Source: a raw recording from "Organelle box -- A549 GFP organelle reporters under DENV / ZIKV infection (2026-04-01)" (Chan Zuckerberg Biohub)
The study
Live A549 human lung adenocarcinoma cells, each well carrying one GFP-tagged organelle marker (SEC61B, TOMM20, EEA1 or CLTA), were imaged every 6 h without virus or after adding Dengue or Zika virus, with two replicate wells per condition.

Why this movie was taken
It is one of 17 Zika fields with the EEA1 marker (wells C5 and C6), collected alongside Dengue (17 fields) and uninfected (16 fields) so that conditions can be compared; it was not chosen for what it shows. This field is from well C5. Left: GFP-tagged EEA1, marking early endosomes, a spinning-disk maximum projection that may not span the whole cell depth, shown at gamma 0.7 with fixed contrast; the brightest parts can saturate. Right: the same field in label-free phase reconstructed from brightfield, one plane. Scale 0.352 µm per pixel, each panel about 210 µm wide. Only 4 frames, at 0, 6, 12 and 18 h after the first; filming began a few hours after virus was added, exact delay and dose not given. No channel shows which cells are infected. Cells can move, divide or detach unseen between frames. Bleaching, drift and focus are uncorrected.

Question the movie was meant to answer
In a well given Zika virus, do the EEA1 signal (brightness, number and distribution of spots) and the cells' shape, number or attachment change over 18 h, or stay the same?

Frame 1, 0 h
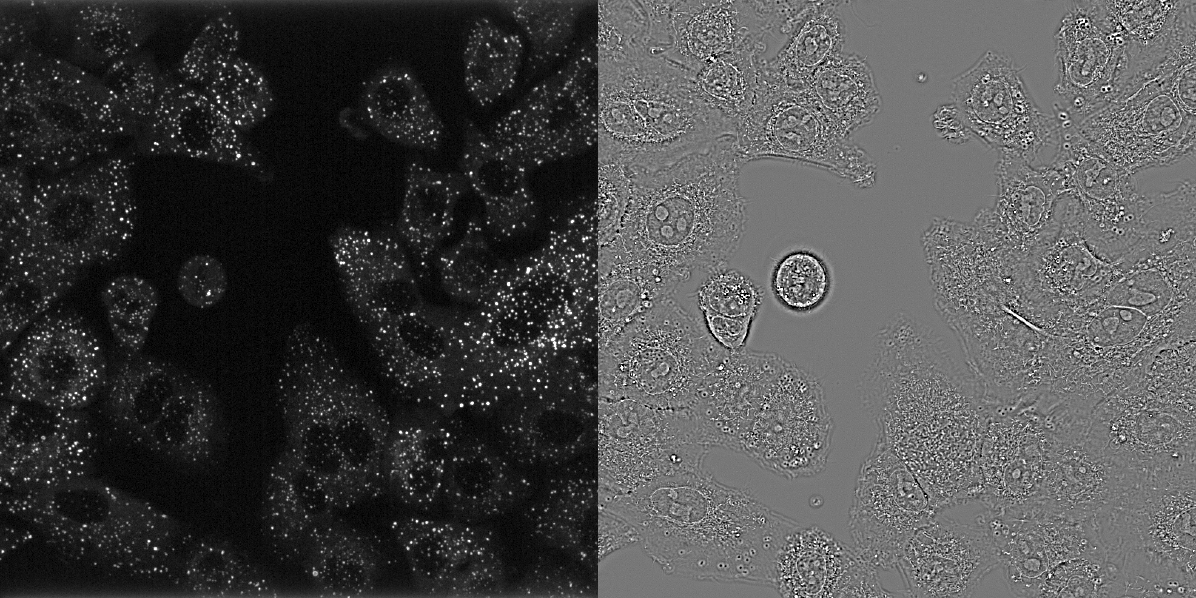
These A549 cells, flat lung epithelial cells, are sorting what they take up through a population of early endosomes that EEA1 marks. EEA1 is known to be recruited from the cytosol by active Rab5 and the lipid PI3P, and it tethers incoming vesicles so that they fuse (PMC12162657). Each GFP spot is therefore probably one early endosome or a tight cluster, and the faint haze between spots fits the unbound cytosolic pool. In Vero cells, Zika enters through clathrin-coated vesicles, meets EEA1 endosomes within minutes and fuses from late endosomes (PMC6500006); flaviviruses then replicate on ER membranes. Filming began hours after virus was added, so much of the first entry may be over, and the movie mostly probes whether later infection disturbs endosomes or cell attachment.

Most cells are well spread, with clear nuclei and nucleoli, in patches around open substrate. Their endosomes are discrete and scattered through the cytoplasm, leaving the nuclei dark. One cell on the right, with two nuclei pressed side by side, carries much brighter spots than its neighbours, which could reflect higher expression, enlarged or clustered endosomes, or saturation. In the gap, one cell is fully round, with EEA1 spots in an even haze and no dark nucleus, which favours mitosis, though a loosely attached or dying cell is possible. Beside it sits a small teardrop-shaped body with two nuclei and a curved boundary between them, so it is probably a recently divided pair or a binucleate cell. None of this identifies which cells are infected; it is the baseline.

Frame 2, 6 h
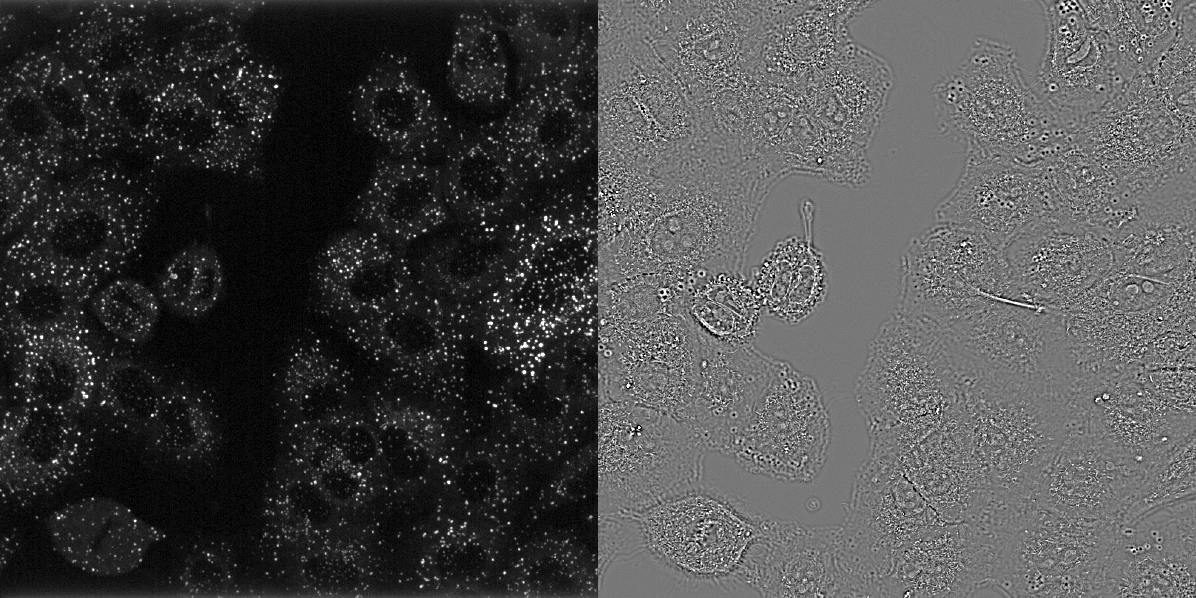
The A549 sheet is still healthy enough to spread and divide. Border cells have moved into the open substrate, which shrinks from about 17% to 13% of the field, and I see no obvious cell loss. At lower left, one cell has rounded up and lost its dark nucleus, keeping only a narrow dark bar across the middle. This fits metaphase, with the nuclear envelope gone and packed chromosomes excluding GFP. It keeps its EEA1 endosomes: spots are about as dense as in the spread cell seen there at 0 h (82 against 79 per 1000 µm²) and as bright. The haze has risen roughly 1.6 to 1.8-fold while the footprint shrank about 1.6-fold, so rounding, which thickens the cell, can account for most of it without EEA1 leaving endosomes.

The previously round cell in the gap is probably the one now touching the teardrop-shaped body and holding a thin process. It now shows two dark nuclei separated by a cytoplasmic seam with endosomes along it, as its neighbour also does. The round cell has therefore probably completed nuclear division, leaving two daughters pressed together or one binucleate cell, which makes death unlikely.

Elsewhere endosomes remain discrete and scattered around dark nuclei. The bright-spotted cell keeps its large endosomes, so that difference persists for hours and looks cell-specific rather than spreading. No clear Zika effect is visible, though infected cells remain unidentified.

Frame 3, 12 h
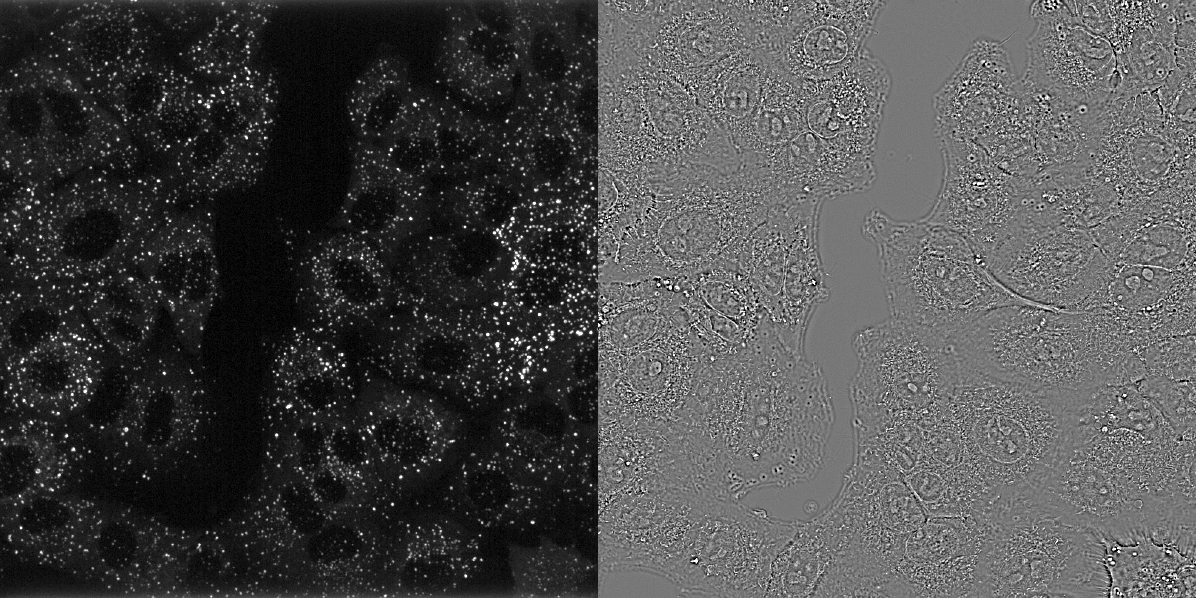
The A549 cells keep spreading and cycling. The two rounded bodies in the gap have flattened against the left-hand patch, and each still holds its own two nuclei, with a seam between them and early endosomes around them. Each is therefore more likely a daughter pair, or a binucleate cell, than one half of a single division.

Where the metaphase-like cell sat, two flat neighbouring cells now show dark interphase nuclei and discrete EEA1 spots. It has probably divided and re-spread, though the division itself fell between frames. Spot density there (about 84 per 1000 µm²) and spot brightness match the metaphase cell, while the haze has fallen as the cells flattened, so the early endosomes seem to have been shared out rather than dissolved and rebuilt. At lower right, where a flat cell with a dark nucleus lay at 6 h, a contracted cell cut by the field edge now shows even haze and no dark nucleus, with retraction fibre-like strands. Its EEA1 spots are still numerous but dimmer, and mitotic entry or stress-related retraction would both fit.

Border cells extend thin lamellae and narrow the gap, leaving about 7% of the field open. The bright-spotted cell persists, and there is still no field-wide endosome change or cell loss to attribute to Zika.

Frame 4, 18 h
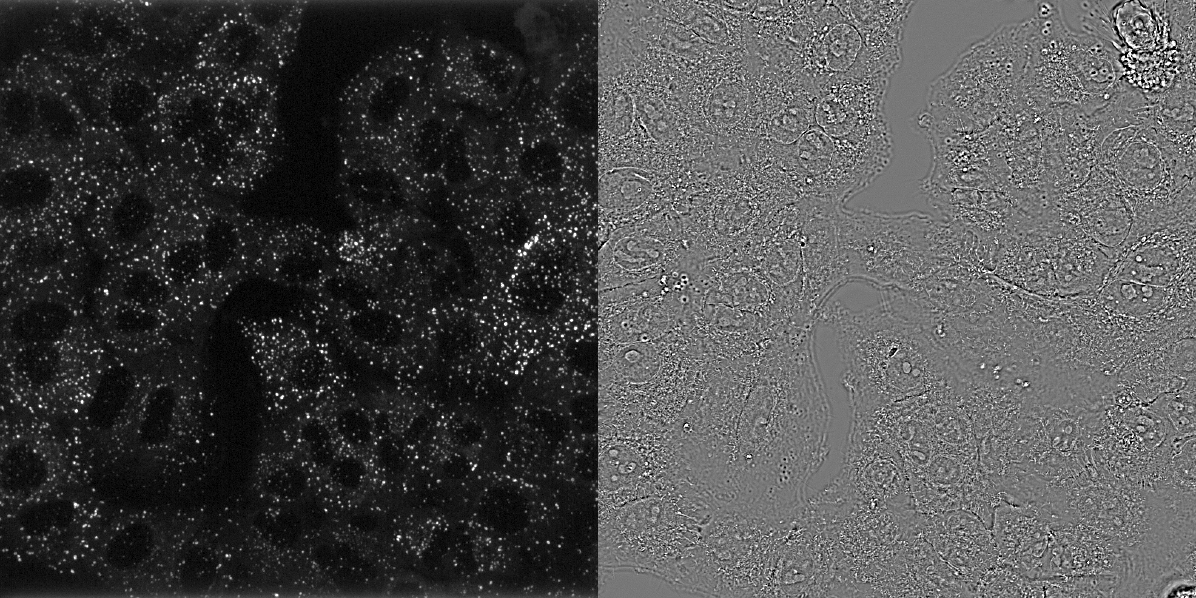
The A549 sheet is closing its remaining gap. Border cells from both sides have met midway, forming a bridge about 20 µm wide that carries a nucleus and scattered early endosomes and splits the open substrate, now about 3% of the field, in two. This probably reflects actin-driven lamellipodial spreading, helped by crowding behind, and shows that most cells still adhere and move. A compact cluster of EEA1 spots beside the bridge could be endosomes gathered near a centrosome or a small overlapping cell.

The first convincing sign of death is at upper right: a rounded, refractile, bleb-like cell with only faint, diffuse GFP and few discrete spots. It lies where a flat cell with a clear nucleus and scattered endosomes was seen at 12 h, and that nucleus can no longer be found. It fits apoptosis or a lytic death, but one such cell may be ordinary turnover; in other work wild-type A549 cultures given low Zika doses lost no confluency over six days (PMC7349056).

The contracted cell at lower right has left its place. A rounded, refractile edge shows at the extreme corner of the field and could be the same cell, so its mitosis remains unproven. The bright-spotted cell keeps as many endosomes, but they are about 30% dimmer than at 12 h; spots elsewhere dim by about 12% and look slightly broader, so focus may explain part of this. Elsewhere endosomes stay discrete, so over 18 h no field-wide EEA1 disruption or cell loss appears.

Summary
A549 cells sort internalised cargo through early endosomes. EEA1, recruited there by active Rab5 and PI3P (PMC12162657), helps incoming vesicles tether and fuse. At 0 h, spread cells carried scattered EEA1 spots around dark nuclei, with open substrate between patches; in the gap sat a round cell without a visible nucleus and a small body with two nuclei. By 6 h border cells had advanced, and the round cell had probably divided its nucleus, because each of two touching rounded bodies now held two nuclei. A lower-left cell had rounded, with a dark central bar fitting metaphase, while keeping its endosomes. By 12 h two flat cells had replaced it, so it probably divided and re-spread, and both rounded bodies had flattened. By 18 h cells from both sides had bridged the gap, probably by lamellipodial spreading and crowding. One upper-right cell then looked rounded and blebbed, with faint, diffuse EEA1, probably dying. One right-hand cell with two nuclei kept unusually bright endosomes throughout, dimming at 18 h.

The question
Partly answered. The EEA1 pattern stays largely the same: spots per cell-covered area go from about 75 to 83 per 1000 µm², with strong differences between cells. Typical spots are about 12% dimmer at 18 h than at 12 h, and about 30% dimmer in the bright cell; slightly broader spots suggest focus contributes. Cells spread, and open substrate falls from about 17% to 3% of the field. Nuclei rise from roughly 40 to nearly 60 by eye, fitting division and migration. Attachment is mostly maintained, with one probable death. Two uninfected fields behave alike: spots rise from 69 to 81 and from 75 to 92 per 1000 µm², while open substrate falls from 32% to 4% and from 28% to 8%. A Dengue field and two more Zika fields also show stable or slightly rising spot density and closing gaps. So nothing here stands out as a Zika effect, but so few fields and unknown infected-cell identity cannot exclude one.

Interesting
1. The metaphase-like cell keeps EEA1 endosomes at unchanged density and brightness, and its haze rises about as much as its footprint shrinks. Rounding is therefore a simpler explanation than EEA1 release. Moderately confident of both, from one cell in projections that may miss depth. Test: image every few minutes with a DNA dye and a PI3P probe, using z-stacks to measure bound and total EEA1.

2. One cell with two abutting nuclei keeps large, bright endosomes for 18 h without its neighbours following. High EEA1-GFP expression could enlarge or cluster endosomes; infection is another possibility. Confident of persistence, unsure of cause. Test: stain Zika envelope or NS proteins and total EEA1, then compare frequency in uninfected wells.

3. Several small nuclei sit close together at lower centre from 6 h on, with more beside them at 18 h where one large nucleus lay at 12 h. They could belong to crowded daughters or to a multinucleate cell after failed division or fusion. Low confidence, because borders are unclear. Test: label membrane and DNA, track lineages, and compare multinucleation with and without virus.

